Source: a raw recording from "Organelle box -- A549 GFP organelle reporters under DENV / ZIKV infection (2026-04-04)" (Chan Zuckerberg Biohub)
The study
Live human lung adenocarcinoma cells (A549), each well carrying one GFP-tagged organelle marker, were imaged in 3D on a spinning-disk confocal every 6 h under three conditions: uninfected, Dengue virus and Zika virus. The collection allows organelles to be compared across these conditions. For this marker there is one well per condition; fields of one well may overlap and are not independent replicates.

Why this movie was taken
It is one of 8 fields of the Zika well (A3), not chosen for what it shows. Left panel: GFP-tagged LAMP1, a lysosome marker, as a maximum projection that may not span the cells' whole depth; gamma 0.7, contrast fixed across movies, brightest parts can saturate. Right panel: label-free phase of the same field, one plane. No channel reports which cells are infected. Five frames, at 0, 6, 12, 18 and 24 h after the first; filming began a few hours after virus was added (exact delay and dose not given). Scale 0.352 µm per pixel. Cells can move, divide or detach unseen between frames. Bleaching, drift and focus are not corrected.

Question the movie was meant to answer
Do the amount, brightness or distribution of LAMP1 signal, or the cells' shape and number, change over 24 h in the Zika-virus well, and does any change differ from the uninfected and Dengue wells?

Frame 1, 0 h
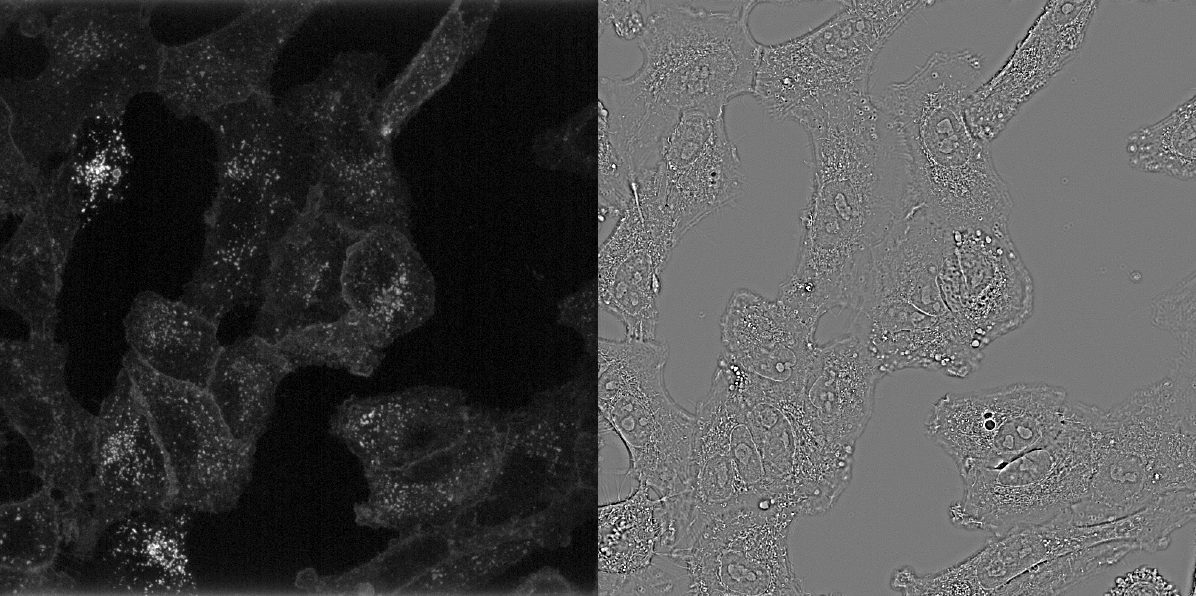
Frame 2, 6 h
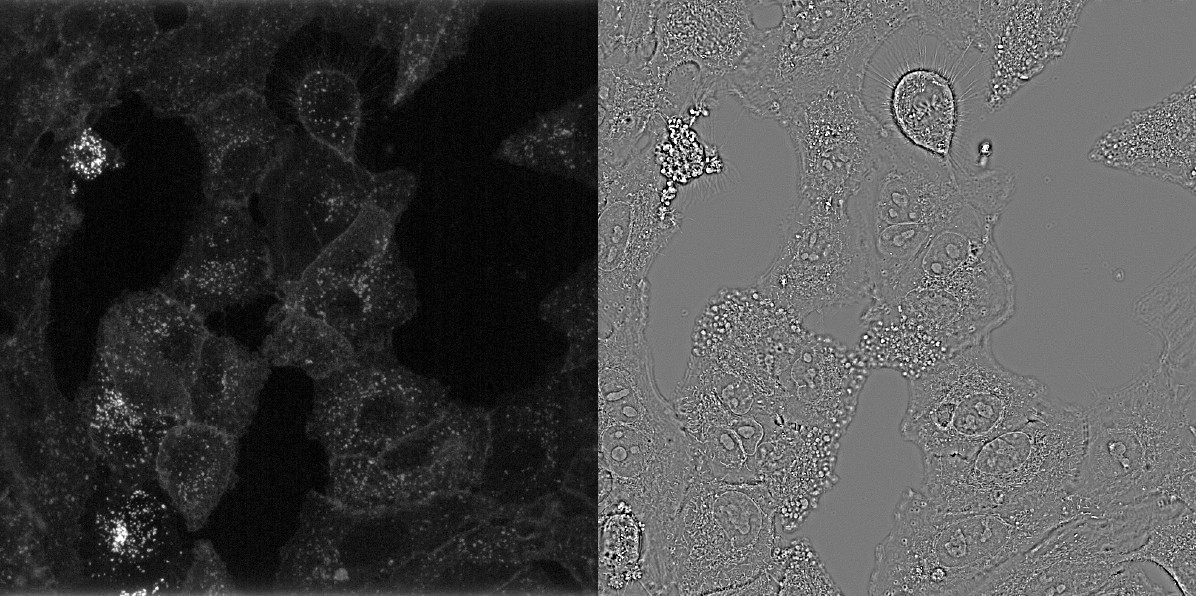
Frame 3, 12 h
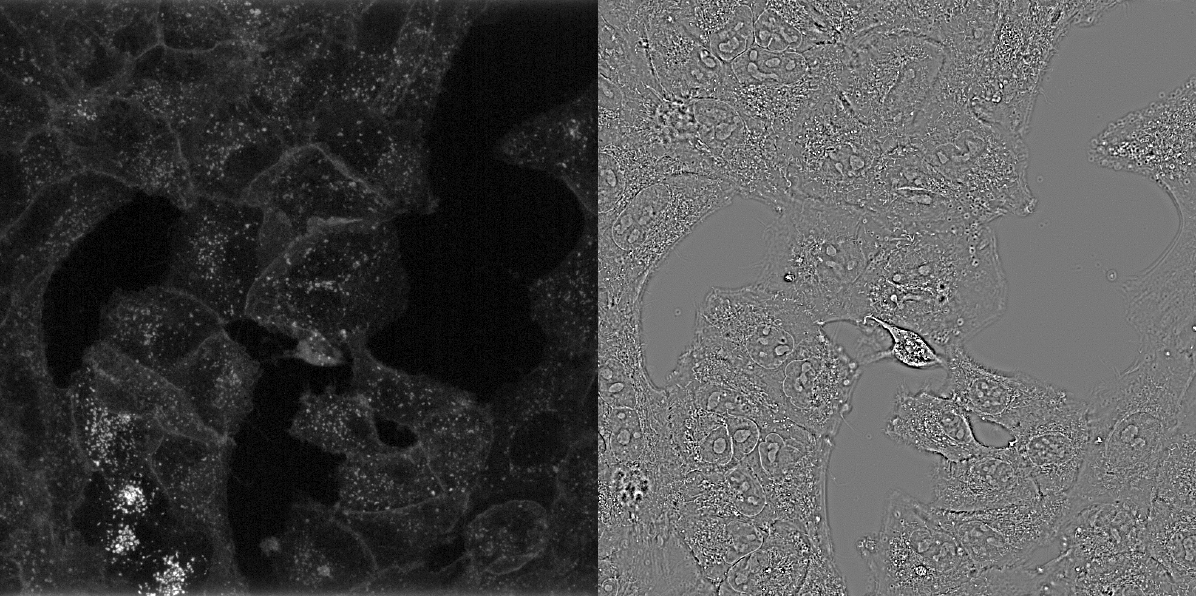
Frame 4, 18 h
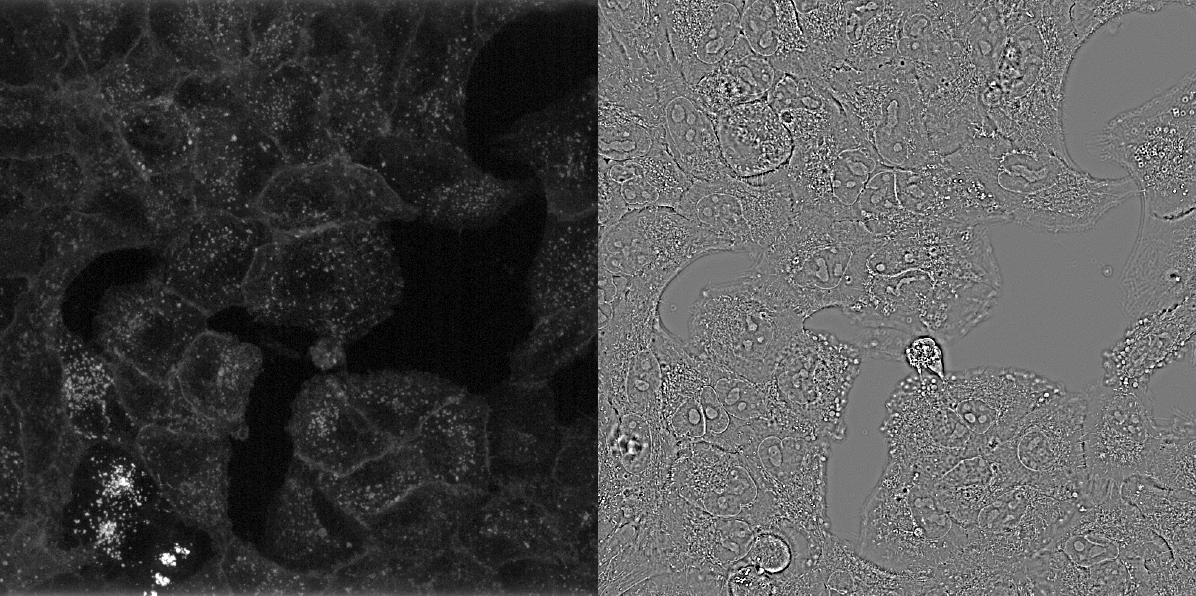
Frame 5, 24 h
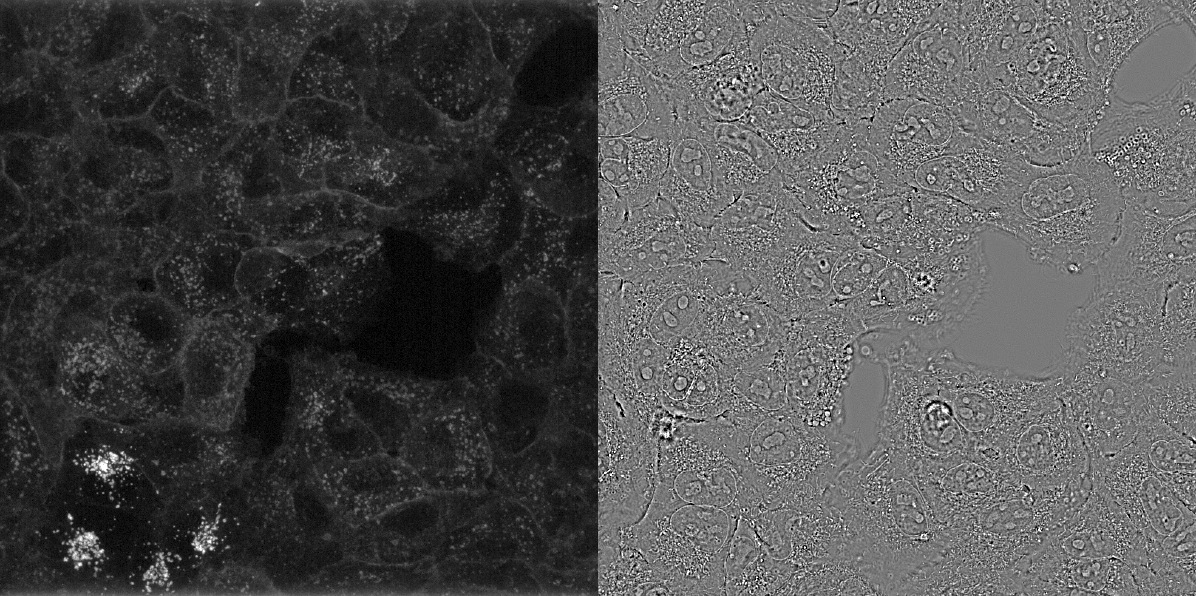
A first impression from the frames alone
Bright-lysosome cells nearly lack surface LAMP1, and the probable daughters keep this state. In the frames, these cells have saturated puncta but darker surroundings and weaker cell outlines than their neighbours. Higher expression alone should raise both pools. The pattern holds as clusters increase to four adjacent cells by 24 h. Inference: a heritable difference in routing (direct Golgi-to-lysosome delivery or fast endocytosis), in GFP survival within lysosomes, or a contaminating subclone with autofluorescent or differently tagged lysosomes. Similar bright cells occur in an uninfected field, so Zika is not required.

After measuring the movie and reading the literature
Some bright-lysosome cells have dimmer LAMP1 haze
In a cell line carrying a glowing lysosome marker, a few cells in two virus-treated fields and one untreated field have very bright spots but less than the usual faint glow over the rest of the cell, perhaps because they carry a different version of the marker or glow naturally, which was not tested.

What cannot be tested comes first: no channel reports surface LAMP1, autofluorescence or genotype, and no division was filmed. The claims that these cells lack surface LAMP1 and pass this to daughters are therefore inferences.

What is seen is narrower. Most cells show moderate LAMP1-GFP spots, an even haze and bright outlines. A few, at the lower left of the main field and beside the left gap at 0 h, have spot signal 4 to 8 times denser than the field and look dark between the spots. Over the nucleus, 5 of 7 bright-cell readings from three movies were dimmer than every measured neighbour; 2 of 7 exceeded one neighbour. In the main movie, 9 of 10 whole-cell regions had 0.47-0.76 of the field's haze, and one had 1.35. The left-gap cell also has a dim thin edge.

Several measurements weaken this. Up to 15% of ordinary tiles are as dark as these regions. A bright-puncta cell just above the group had 1.4-2.0 times the field's haze in 4 of 4 frames. Unselected windows show no separate low-haze population, and in the uninfected field the brightest windows had more haze. The collapsed bright cell has little rim, but it is blebbed and may be dying; a second rounded bright cell was not clearly rimless. The projection may miss upper membrane, so it could contribute, though same-frame neighbours share the settings.

Persistence is suggestive: one large cell, then two clusters, an adjacent rounded pair and four neighbours. At least one cell entered from the border.

The look appears in 2 of 5 other movies, one uninfected, so Zika is not required. Two of the others lack a case, and Dengue 3 is unscorable.

More of the same reporter should raise both pools, and ordinary regions agree weakly. I favour a minor subclone with a different GFP source, at about 45%. A tag near LAMP1's YQTI uptake motif might raise the surface pool in most cells but not in a variant; tag position is unknown. Autofluorescent granules in unlabelled cells are a serious rival, since one GFP-dim cell has haze at gap level. An inherited routing state has no direct support.

No paper comes with the data. The nearest opened paper, PMC13193097, shows that LAMP1's surface share can rise after perturbation; searches found no report of cells like these. Practical value: such cells could distort field averages and be mistaken for a viral effect.

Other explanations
(a) Cells without usable GFP but with autofluorescent granules, about 25%. For: a GFP-dim cell in Zika 3 has haze at gap level (3.0 vs gap 3.2; field 10.3), so low haze is what an unlabelled cell shows. Against: that cell (n=1) lacks bright spots (99th percentile 7.7); bright cells look ordinary in phase. Untested without another channel.
(b) A different routing state of the same reporter (direct delivery, fast endocytosis, less recycling), about 13%. For: such routes exist. Against: no evidence of kinship or switching; total spot signal is also higher.
(c) Slower loss of GFP in lysosomes, about 7%: explains bright spots, not low haze.
(d) Projection, thickness or focus, about 8%. The projection may miss part of the cell depth, so a bright cell's upper membrane could be cut off, and flat cells look dim. Against: neighbours in the same frame share the settings; low signal also at one thin edge; bright spots are not blurred (one-pixel ratio 0.39-0.42 vs 0.48-0.52). Cannot be fully excluded without the stacks.
(e) Zika effect, about 2%: present in an uninfected field and at the first frame.

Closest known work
Nearest opened: PMC13193097 (passages). LAMP1 goes mainly through the plasma membrane, YQTI is needed for AP-2 uptake, and Arl8b loss raises surface LAMP1. Same: the surface/lysosome balance can shift. Differs: perturbed populations, opposite direction.
PMC11809577 (opened, one passage): VPS41-Arl8b and LAMP carriers, mechanism only.
PMC3931630 (not opened, abstract): tags on lysosomal proteins can be degraded, quenched or change trafficking; luminal NPC2, no subclones.
PMC8836802 (not opened, abstract): uneven lysosome inheritance in neural stem cells.
Left as new: only a description of a few bright-spot, low-haze cells in this reporter line; reporter heterogeneity itself is ordinary (established knowledge).

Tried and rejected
The unselected window test did not separate bright cells by haze in every field and in uninfected 3 ran the other way; windows mix neighbours and halo. A mask-based edge-depth profile failed: it missed the left gap, and deeper bins were brighter in the bright cell because of spots. Nuclear, edge and rim regions were hand-placed, not blinded, and few. The 0 h left-gap nucleus (3.3) had no neighbours measured. Zika 6's cluster splits in two by 24 h, but phase does not prove division. Prevalence was not estimated.

